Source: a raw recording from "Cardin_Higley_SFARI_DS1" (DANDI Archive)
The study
MeCP2 regulates gene expression; its loss causes Rett syndrome and its excess causes MECP2 duplication syndrome. The authors image the neocortex of awake, head-fixed control, MeCP2 knock-down and MeCP2 overexpression mice to compare large-scale activity.

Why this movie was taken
It is one recording of that collection, not chosen for its content: female mouse 20030, CRISPR MeCP2 knock-down. Dorsal neocortex, both hemispheres from above, possibly rotated or mirrored. GCaMP (470 nm excitation) brightens with pooled neural activity; the authors corrected for blood flow. Left: fluorescence. Right: dF/F against each pixel's clip mean, black -3.8% to white +3.0%, smoothed. Midline and rear-vein changes are likely residual blood signal; mottling is noise. The 200 frames cover 0 to 59.7 s, about 0.3 s apart, each averaging 3 raw frames at 10 Hz; every 4th image line is used. Motion and bleaching were not corrected in making the clip. No spatial scale; no stimulus listed. Mean wheel speed was 0 cm/s at 0-2 s and 22-24 s, 3 at 20-22 s, and 6-24 otherwise; face movement was lowest (20 and 25 of 100) in the two zero-speed bins.

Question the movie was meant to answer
How does activity across the dorsal neocortex vary over this minute, and does it vary with running and face movement?

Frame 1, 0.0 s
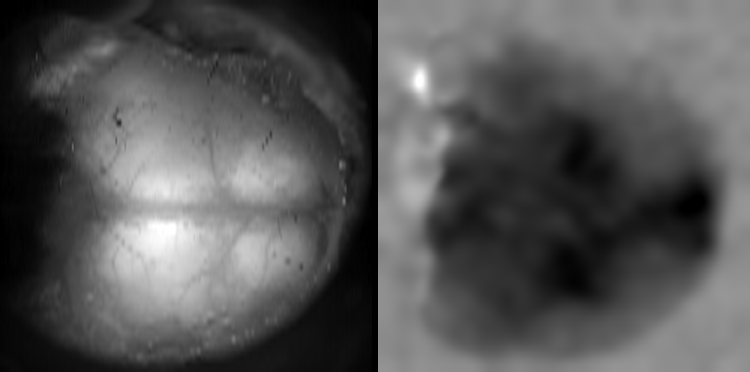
The dorsal neocortex of an awake, head-fixed mouse lies exposed from above, its two hemispheres divided by the midline sinus. Matched to other mice in this collection, the narrow, domed end is frontal, and the broad end, where the midline meets the transverse sinuses, is caudal. Each point pools GCaMP from many cell bodies, dendrites and axons, so the signal reports summed calcium entry during local activity, not single spikes. Callosal connections and shared thalamic and neuromodulatory inputs normally couple matching areas of the hemispheres. In other mice, cholinergic and noradrenergic axons across dorsal cortex become active with facial movement and locomotion (PMC10238096). This female carries a CRISPR knock-down of MeCP2, which regulates gene expression in neurons; one animal cannot show what that loss changes. The recording asks how cortical activity follows running and face movement.

The cortex is now in a low state, about 2% below its average for the minute over most of both hemispheres and more than 3% below in two roughly mirror-image patches at mid-length, where limb somatosensory cortex would lie. This fits the still wheel and low face movement of the first two seconds, and probably reflects quiet wakefulness with weak arousal drive. Below average does not mean silent, and uncorrected bleaching would bias early frames upward, not down. The equally low frontal midline is likely partly residual blood signal, though quiet medial motor areas could contribute; the bright caudal rim probably marks movement at the tissue edge.

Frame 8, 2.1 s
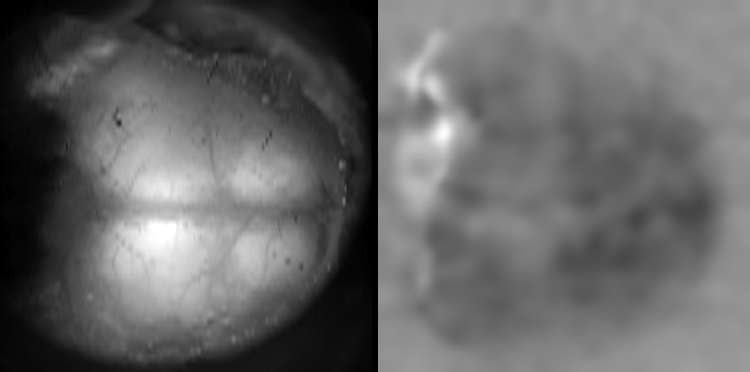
The cortex is climbing out of its low state, and the rise begins before the wheel turns on average: whole-cortex signal moves from 1.9% below average at 1.2 s to 1.4% below at 1.8 s, while mean speed is still 0, then to 0.9% below at 2.1 s, just inside the first running bin. This order suggests that arousal or movement preparation, rather than feedback from running limbs, starts the rise, probably through neuromodulatory and thalamic input that depolarises many areas together. Small early movements could also contribute, and about half of the rise comes only at the last step.

Recovery is slightly uneven. Caudal cortex beside the midline, probably retrosplenial and medial visual areas, lightens first, by about 1.5 s. The two mirror-image patches and the frontal midline stay lower and, at 2.1 s, are still 1.2-1.5% below average, less than half their opening depth. The early caudal change lies near the sinus confluence and may include residual blood signal. Nearly all the cortex remains below its average, so this is recovery, not yet strong activation. The caudal rim's abrupt change at 2.1 s probably marks tissue movement as the mouse moves.

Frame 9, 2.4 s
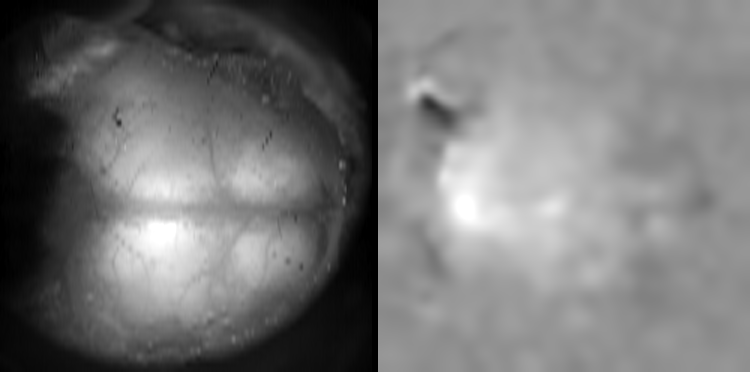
The cortex jumps from its lingering low state to about or above its average within one 0.3 s step, much faster than the earlier climb. Both hemispheres brighten together, which fits a shared arousal or movement-related drive reaching many areas at once, and GCaMP can rise this quickly when many neurons fire together. The step falls just inside the first running bin, but with 2 s speed averages its order relative to the first stride stays open.

The gain is graded from back to front. Caudal medial cortex, probably retrosplenial and medial visual areas, rises furthest above average, the possible limb patches reach about 1% above, and frontal cortex only reaches about its average. In other mice with brain-wide GCaMP, activity also follows running speed most closely in posterior dorsal cortex (PMC10997332). The brightest spots lie on the midline, and the caudalmost sits by the sinus confluence near a rim that flips from bright to dark, so venous blood signal and tissue movement probably inflate them; the broad rise beyond is better evidence of neural activity.

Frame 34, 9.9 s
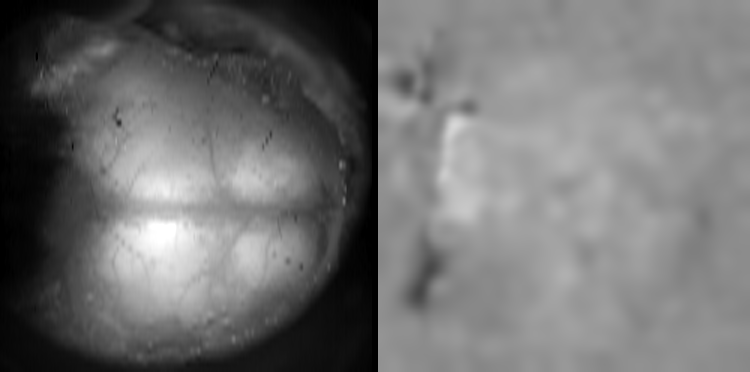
The cortex fires a broad burst after running begins, then settles while the mouse keeps running. By 3.6 s the cortex averages 1.3% above its mean, with caudal cortex strongest and one limb patch clearly raised, extending the earlier caudal-weighted rise. Most of this excess is gone by 4.8 s, when the middle and front stay slightly raised and the caudal midline dips below average through 6.6 s. Because running fills most of the minute, "average" is close to this animal's usual running level, so activity does not simply scale with running. The burst probably reflects a transient arousal or movement-onset drive, though in other mice calcium-independent GFP in visual cortex also rises about 1% at running onset (PMC12119086), so any uncorrected blood signal would add to it.

A second, weaker burst starts caudally at 7.8 s and becomes lopsided by 8.7-9.0 s, when one limb patch reaches about 2.2% against 1.2-1.6% in its mirror partner. This suggests more lateralised input, perhaps from an asymmetric movement. Between them, at 8.4 s, the front falls by almost 3% at the midline for a single 0.3 s frame while the caudal midline saturates; such an opposed, one-frame flip is probably brain movement or venous signal, not firing. The burst has largely faded by 9.3 s.

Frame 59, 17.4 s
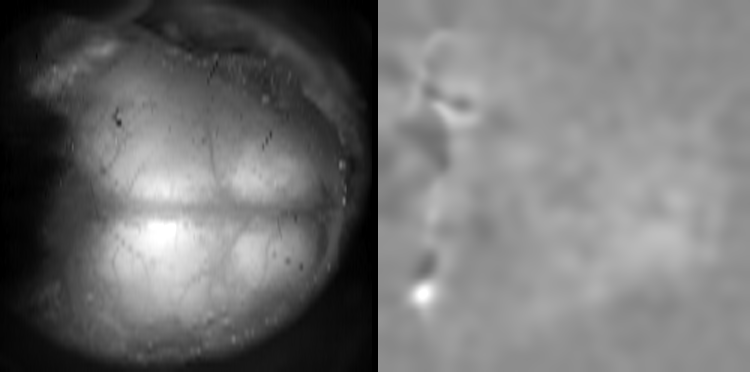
The cortex keeps firing brief bursts on top of sustained running, returning near its average between them, which supports the earlier point that activity does not simply follow running. At 11.1 s, one hemisphere's limb patch is strongest (1.7% against 1.0% in its partner), while the frontal midline falls below average for one frame. By 12.3 s most cortex is back near average and the caudal midline is 2.5% low; it dips again at 14.1-15.3 s. These dips sit at the sinus confluence, so residual blood signal is likely, with retrosplenial quieting possible.

At 15.9-16.5 s a broader rise covers the caudal and middle cortex of both hemispheres. The two limb patches are equal at 16.2 s (1.3% each), so this burst looks like shared drive rather than a repeat of the one-sided input. The frontal midline again drops for a moment, to 1.2% below average at 16.5 s. By 17.4 s the rise has faded, leaving a weak excess in frontal cortex of one hemisphere, possibly motor areas.

The saturated caudal rim and faint frontal edge outline at 11.1 s suggest tissue movement, so the caudal extremes and the brief frontal midline drops are weak evidence of neural change.

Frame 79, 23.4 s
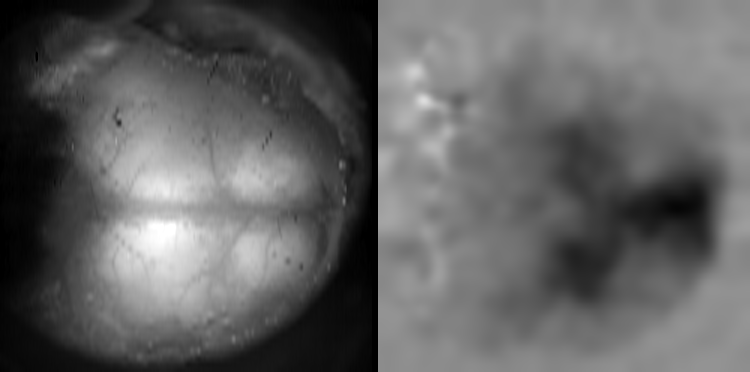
The cortex drops into a low state as the mouse stops, the clearest link to behaviour so far. A brief burst starts in one limb patch at 18.0 s (1.8% against 0.8%) and spreads to both hemispheres at 18.3 s; most cortex is near average by 20.4 s. A caudal-weighted rise at 21.3 s, while mean speed is only 3, shows that slowing alone does not quiet the cortex, although the saturated caudal midline there is probably partly venous. From 22.2 s, in the zero-speed, low-face-movement bin, the limb patches and frontal midline fall first, reaching more than 1% below average at 22.5 s while caudal cortex is still near or above average. Caudal cortex joins at 23.1-23.4 s. This order suggests that limb and motor areas lose movement-related input first, before arousal drive wanes more widely.

The deepest lateral losses form mirror-image patches, as in the opening stillness. One overlaps the patch that led the 18.0 s burst, so the same area swings high during running and low at rest, as limb somatosensory cortex might. Stillness lowers both sides, whereas several bursts favoured one. The still lower frontal midline is probably partly sagittal-sinus blood signal, though quieting of medial motor cortex could contribute.

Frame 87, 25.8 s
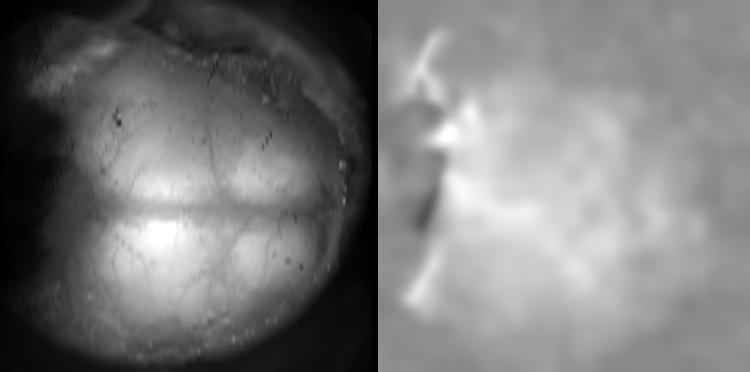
The cortex reaches its deepest low of this stop, then returns to a shared active state, repeating the sequence that opened the minute. Both hemispheres keep falling through 23.7 s to a minimum at 24.0 s, about 2.5% below average, with the mirror-image patches and frontal midline deepest at about 3.7%. Partial recovery at 24.6 s slips slightly by 24.9 s. At 25.2-25.5 s the caudal half is near average while the limb patches and front lag: lateral caudal cortex has regained about half of its eventual rise by 25.2 s, the patches about a fifth. By 25.8 s nearly all the cortex is above average, with caudal medial cortex brightest.

The bin from 24 to 26 s averages 6 cm/s, so running probably began before or around that final jump, while much of the cortex was still low. The burst may therefore need arousal drive or sensory feedback to build up, rather than marking the first stride. The early caudal recovery would suit arousal-related input to visual and retrosplenial areas, and the patches' late swing from lowest to above average supports a limb somatosensory area. Venous signal and tissue movement may inflate the caudal edge at 25.8 s, but not the broad rise.

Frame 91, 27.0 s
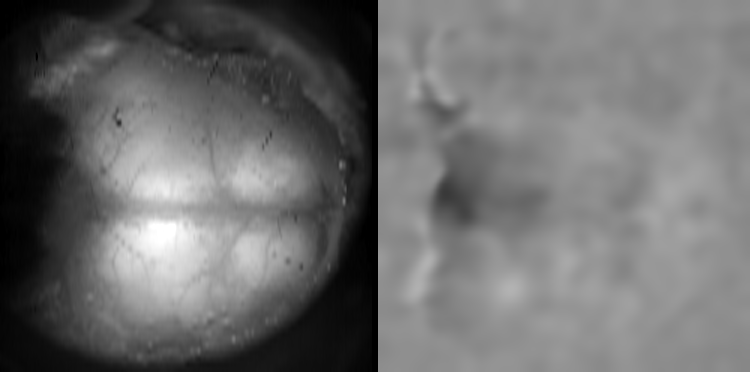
The cortex completes its running-onset burst and ends it within about a second, although the next bin averages 24 cm/s. At 26.1 s both hemispheres reach their peak, about 1.6% above average, the highest of the movie so far, and the strongest signal has moved from caudal medial cortex to the middle of the hemispheres. Both possible limb patches are high (2.5% and 2.9%), highest in the one that led earlier bursts. This order would suit an arousal-related drive reaching visual and retrosplenial areas first, followed by sensory feedback from the limbs, though a shared input arriving with different delays could look the same.

The caudal midline also falls first, fading at 26.4 s and dropping below average by 26.7 s, while frontal cortex stays slightly raised. By 27.0 s most cortex is near average and the caudal dip has deepened to 1.5% below. The same burst and caudal-midline dip followed the first start, so onset activity looks transient. The dip may reflect reduced drive or local inhibition in retrosplenial cortex, but its place at the sinus confluence, just after a burst, makes residual blood signal more likely.

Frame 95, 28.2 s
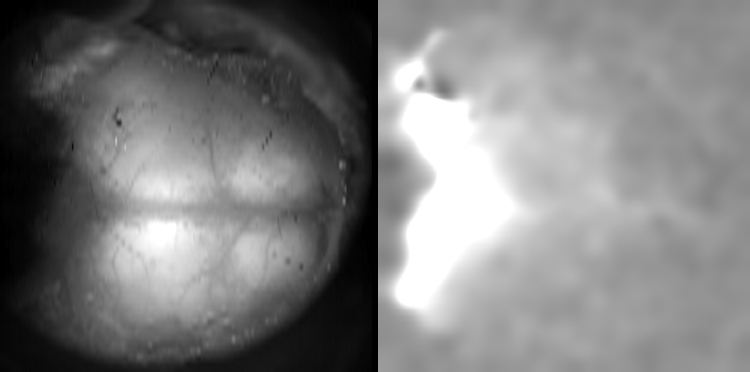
The cortex holds near its running level as the caudal-midline dip recovers, then rises modestly in the caudal half. The dip outlasts the burst, drawing into a band along the midline at 27.3 s, fading at 27.6 s and gone by 27.9 s. This shape and place strengthen the residual-blood explanation, although slow recovery from reduced drive or local inhibition in retrosplenial cortex remains possible.

At 28.2 s, a wedge along the caudal margins of both hemispheres, tapering forward along the midline, saturates within one 0.3 s step. It lies where the transverse sinuses join the sagittal sinus, and other mice in this collection show a similar triangle there while running. In those mice the triangle lasts for seconds, so the speed here, and the rim's sharp darkening one frame earlier, point to movement of the brain or sinus as well; the surface vessels show no measurable sideways shift, so any movement was probably in depth. The wedge is therefore poor evidence of firing. The better neural evidence is the weak rise in front of it, greater in the hemisphere that had not led earlier bursts, while frontal cortex stays near average. This resembles the earlier brief, caudal-weighted bursts during running more than a return of the whole-cortex onset burst.

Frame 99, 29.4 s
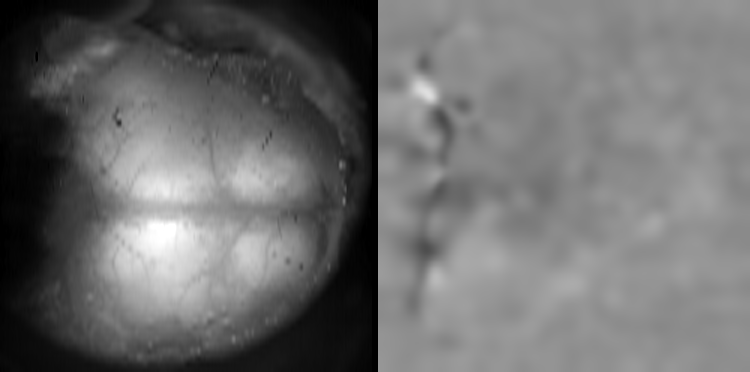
The cortex returns to its running level over about a second, while the wheel bin averages 13 cm/s, so another brief rise ends without the mouse stopping. The two parts of the earlier signal end differently. The saturated caudal wedge collapses mostly by 28.5 s, leaving one bright patch at the caudal edge and a spot on the caudal midline that fades by 29.4 s. GCaMP released from a strong, synchronous burst would usually fade more gradually, and a faint outline appears along the frontal cortical edge in the same frame, so movement or venous signal still looks the likelier main cause.

The weak rise in front of the wedge persists across both hemispheres at 28.5 s, declines through 28.8 s and is nearly gone by 29.1 s. This slower decay better fits calcium clearing as a shared input wanes. By 29.4 s most cortex is near average, with a faint caudal-midline dip, perhaps residual blood signal again, and a slight excess left in one hemisphere.

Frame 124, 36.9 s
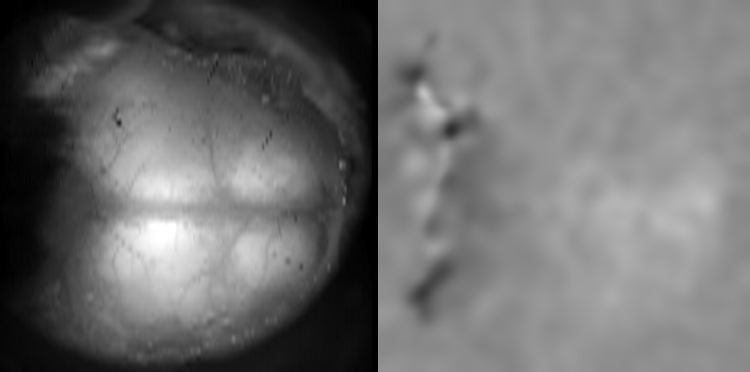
The cortex alternates small bursts and dips around its running level, and near the end it falls briefly across both hemispheres although the mouse runs. A burst at 30.0 s favours one limb patch (1.5% against 0.8%). The caudal midline then dips, to 1.5% below average at 31.2 s and 2.2% below at 33.0-33.3 s, while the rest stays near or slightly above average. At 33.6 s a broad rise interrupts this and the caudal midline flips to strongly positive in one step, too abrupt and local for calcium alone; movement or venous signal at the sinus confluence probably drives much of the flip.

At 34.5-34.8 s, lateral caudal cortex, possibly visual, brightens in one hemisphere only, beside a saturated spot at the rim, so movement may contribute. Meanwhile the rest sinks, and at 35.1 s the whole cortex averages 0.7% below its mean, with both limb patches at 1.3% and the frontal midline at 1.5% below. Speed averages 17 cm/s and face movement is at its highest, so neither keeps the cortex up at every moment. By 35.7 s a modest rise covers the caudal and middle cortex of both hemispheres. It is gone by 36.9 s, leaving a faint frontal-midline excess of uncertain, possibly vascular, origin.

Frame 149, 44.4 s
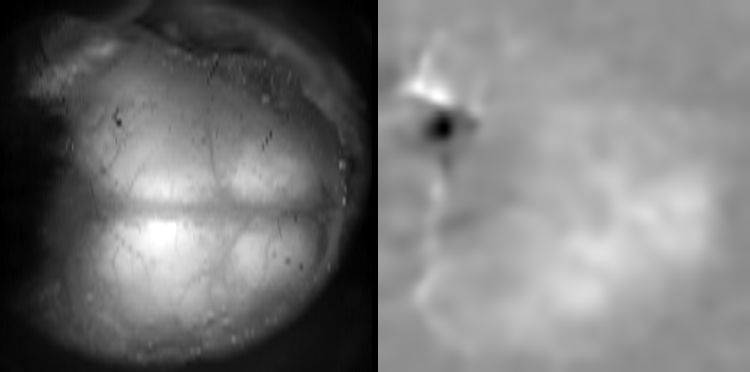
The cortex holds near its running level for several seconds, dips along the caudal midline, then fires a burst weighted toward limb and frontal areas, all while the wheel bins average 12-21 cm/s. At 38.1 s the caudal rim saturates dark, and 0.3 s later the caudal midline saturates bright, while the cortex in front barely changes, so these extremes say more about movement or venous signal than about firing.

By 42.0 s a dip of about 2.6% tapers forward along the midline from the caudal edge, and by 43.2 s it has shrunk to a patch near that edge. Reduced drive or local inhibition in retrosplenial cortex could cause it, but its shape and place favour residual blood signal.

At 43.8 s both hemispheres rise together, by about 1%, with medial frontal cortex (1.8%) and both limb patches (1.3% and 1.5%) raised. By 44.4 s the burst has become lopsided: one limb patch holds 1.8% against 0.9% in its partner, and frontal cortex on that side is also higher, while the caudal midline only returns near average. This differs from the caudal-weighted onset bursts and would suit joint motor and limb sensory activity, perhaps with an asymmetric movement. The frontal signal reaches the midline, so sagittal-sinus blood signal could add to it.

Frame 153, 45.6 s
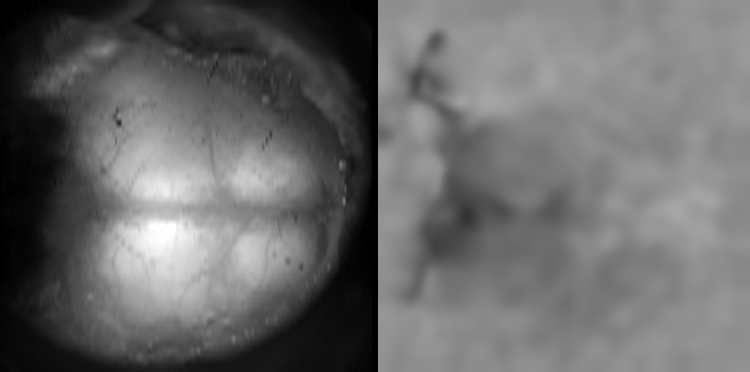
The cortex ends its lopsided burst within about 0.6 s, then its caudal half sinks below the running level, although the wheel still averages 20 cm/s. The possible limb patch fades first, largely gone by 45.0 s, while the frontal midline stays raised (1.4% at 44.7 s, 0.8% at 45.0 s) and keeps a faint excess at 45.6 s. The staggered decay fits a brief limb sensory input that ends before medial motor activity, but slower clearing of calcium or blood signal at the sagittal sinus would look similar.

The caudal-midline dip grows as the burst fades: a spot near the caudal edge at 44.7 s, a thin line along the midline by 45.3 s, and a broad shallow loss across both caudal halves by 45.6 s. The thin line suits residual blood signal, but the lateral spread, away from where the burst was strongest, better fits reduced drive or local inhibition in retrosplenial and visual areas. The rim's flip from bright to dark indicates tissue movement, which may deepen the caudalmost loss.

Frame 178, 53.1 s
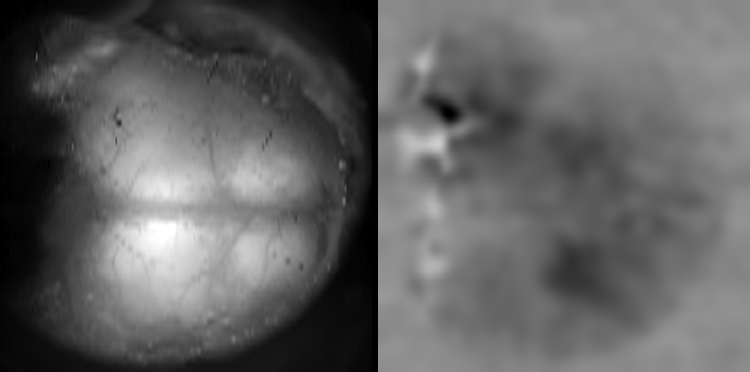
The cortex slides into a low state as the mouse slows without a recorded stop: the wheel averages 18, 14 and then 7 cm/s over the last three bins, its slowest since the restart, while face movement stays moderate. A pause too brief to zero the bin average, or waning arousal during running, could explain it.

The caudal loss at 45.6 s has largely recovered by 46.2 s, and most cortex stays near its running level through 49.2 s, apart from a caudal-midline dip of about 2% from 48.0 s that is probably partly venous. At 50.4 s a brief burst lifts the caudal midline strongly and the rest weakly. The caudal midline then stays raised while the limb patches and frontal cortex sink, the same order as at the recorded stop. The loss deepens from 51.9 s to a trough at 52.8 s, about 1.3% below average, roughly half as deep as at rest, and is still present at 53.1 s. It is deepest in the mirror-image patches, one stronger. These possible limb areas may lose input as the mouse slows, which weakens their use as a simple marker of stillness. Slow bleaching could lower late frames slightly but would not create paired patches within seconds. The caudal rim's extremes, especially at 48.0 s, probably reflect tissue movement.

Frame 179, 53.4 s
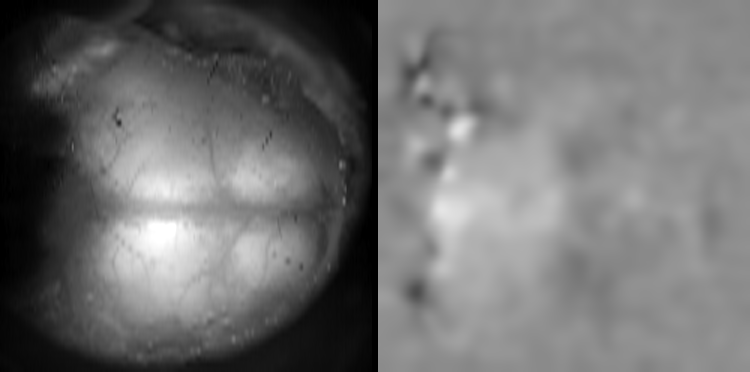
The cortex leaves its low state in one 0.3 s step, with most of the caudal half of both hemispheres rising above its average and frontal cortex returning to about average. The speed and symmetry suggest a shared drive reaching both sides at once, probably thalamic or neuromodulatory. Caudal medial cortex ends highest, while the mirror-image patches recover most of their loss but stay slightly below average. The caudal cortex started from a shallower low, so its height here does not show that it moved first: each region rises together in this one step. The clearer caudal lead came at 25.2-25.5 s.

Here, though, the wheel bin averages 7 cm/s. The mouse may have slowed or paused and then sped up within the bin, or the cortex may make this transition without a change in running. The patches' lower level would suit limb areas awaiting sensory feedback, but their deeper starting point explains it as well. Tissue movement and venous signal probably inflate the caudalmost spots, where the rim's extremes rearrange in the same step, but not the broad rise in front of them.

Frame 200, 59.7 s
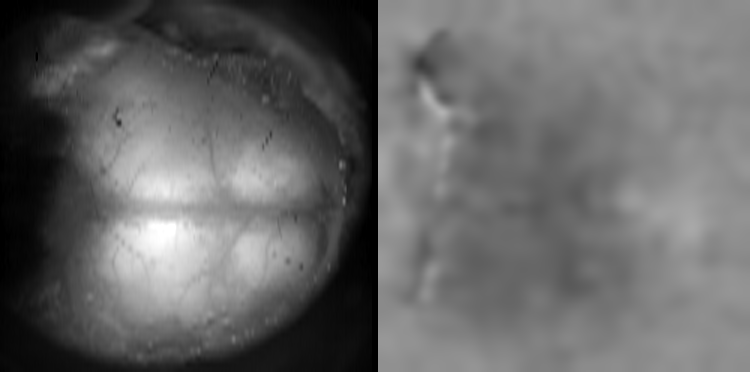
The cortex completes the burst that began at 53.4 s and then falls back below average. The peak comes at 53.7 s, about 0.9% above average and strongest in caudal cortex (about 2%), and by 54.3 s most of both hemispheres is below average again. The exit from the low state was therefore a brief burst, not a lasting return to the running level. The cortex then stays 0.4-0.8% low to 59.7 s while the wheel averages 17-24 cm/s, among its fastest speeds. The caudal midline, which was highest in the burst, fluctuates around average from 55.8 s, while the frontal midline stays near average, possibly from medial motor activity or residual blood signal.

The mirror-image patches stand out less than at rest, so this is not simple loss of limb input. Fewer synchronous bursts or waning arousal could contribute, but fluorescence at the running level also drifts down by roughly 0.5% over the minute, so slow bleaching could account for much of the shallow late low. It cannot explain the fall within 0.6 s. Across the minute, both stops accompany lows and restarts accompany bursts, yet running alone does not set cortical activity. One knock-down mouse cannot show whether MeCP2 loss matters here.

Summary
The dorsal neocortex moves between low and active states, probably as shared neuromodulatory and thalamic input, sensory feedback and callosal links excite or release many areas together. GCaMP reports the pooled calcium entry. In the opening stillness (0 s) both hemispheres were about 2% below average, deepest in mirror-image mid-length patches and along the frontal midline. The cortex began recovering by 1.2-2.1 s, jumped at 2.4 s and burst by 3.6 s, strongest caudally, then returned near average although running continued.

Brief bursts followed during running, several favouring one limb patch (8.7, 11.1, 18.0-18.3, 30.0, 44.4 s). When the mouse stopped, limb and frontal areas fell first (22.2-22.8 s), then caudal cortex, to a minimum at 24.0 s. At the restart, caudal cortex recovered first (25.2-25.5 s), the burst peaked at mid-length (26.1 s), and it ended by 27.0 s. A short broad low came at 35.1 s during running. Another, as the mouse slowed, bottomed at 52.8 s, broke in a burst at 53.4-53.7 s and returned by 54.3-54.6 s, remaining shallow to the end. The caudal wedge at 28.2 s and caudal-midline dips lie over the sinus confluence and are probably mostly movement or blood signal.

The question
The movie answers this partly. Activity varies as shared low states, broad bursts and smaller regional or one-sided rises. The two still, low-face-movement bins contain broad lows, and bursts accompany both restarts (2.4-3.6 and 25.8-26.1 s). Across the thirty 2 s bins, whole-cortex signal correlates more with face movement (0.64) than with speed (0.43), but without the two still bins little remains (0.25 and 0.08). The relation is therefore mainly stillness against movement, not graded speed. Lows at 35.1 s, with the highest face movement, and after 54.3 s, at 17-24 cm/s, show that neither sets activity alone, although slow bleaching of roughly 0.5% may explain much of the last one. Running and face movement were lowest together, so their effects cannot be separated. Two stops, 2 s behavioural averages, tissue movement and residual blood signal limit the inference. One knock-down mouse without controls says nothing about MeCP2's effect.

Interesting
1. Limb and frontal areas fall first at the stop (22.2-22.8 s), and caudal cortex, probably visual and retrosplenial, recovers first at the restart (25.2-25.5 s). The exits at 2.4 and 53.4 s show no clear lead once each area's swing is allowed for. In other mice, posterior cortex follows running speed most closely (PMC10997332). Arousal-related input may persist or return there while limb feedback is absent. I am moderately sure of the order in this one stop and unsure of the cause. Frame-rate wheel and face traces, with lag analysis over many motion-corrected stops, would test it.

2. The mirror-image patches are lowest at rest (0, 24.0 s), and one leads several lopsided bursts. They could be limb somatosensory cortex, but similar patches at 52.8 s show they do not mark stillness alone. My confidence is low to moderate. Map limb and whisker responses, then compare bursts with tracked limb movements.

3. The caudal midline dips and flares during running (dips 26.7-27.3, 33.0, 42.0 s; flares 28.2, 38.4 s). Retrosplenial activity or inhibition is possible, but the place and triangular shape match the sinus confluence, where other mice here show a similar signal, so I favour blood or movement. A calcium-independent fluorophore or 405 nm control, and two-photon imaging of retrosplenial neurons beside the sinus, would separate these.

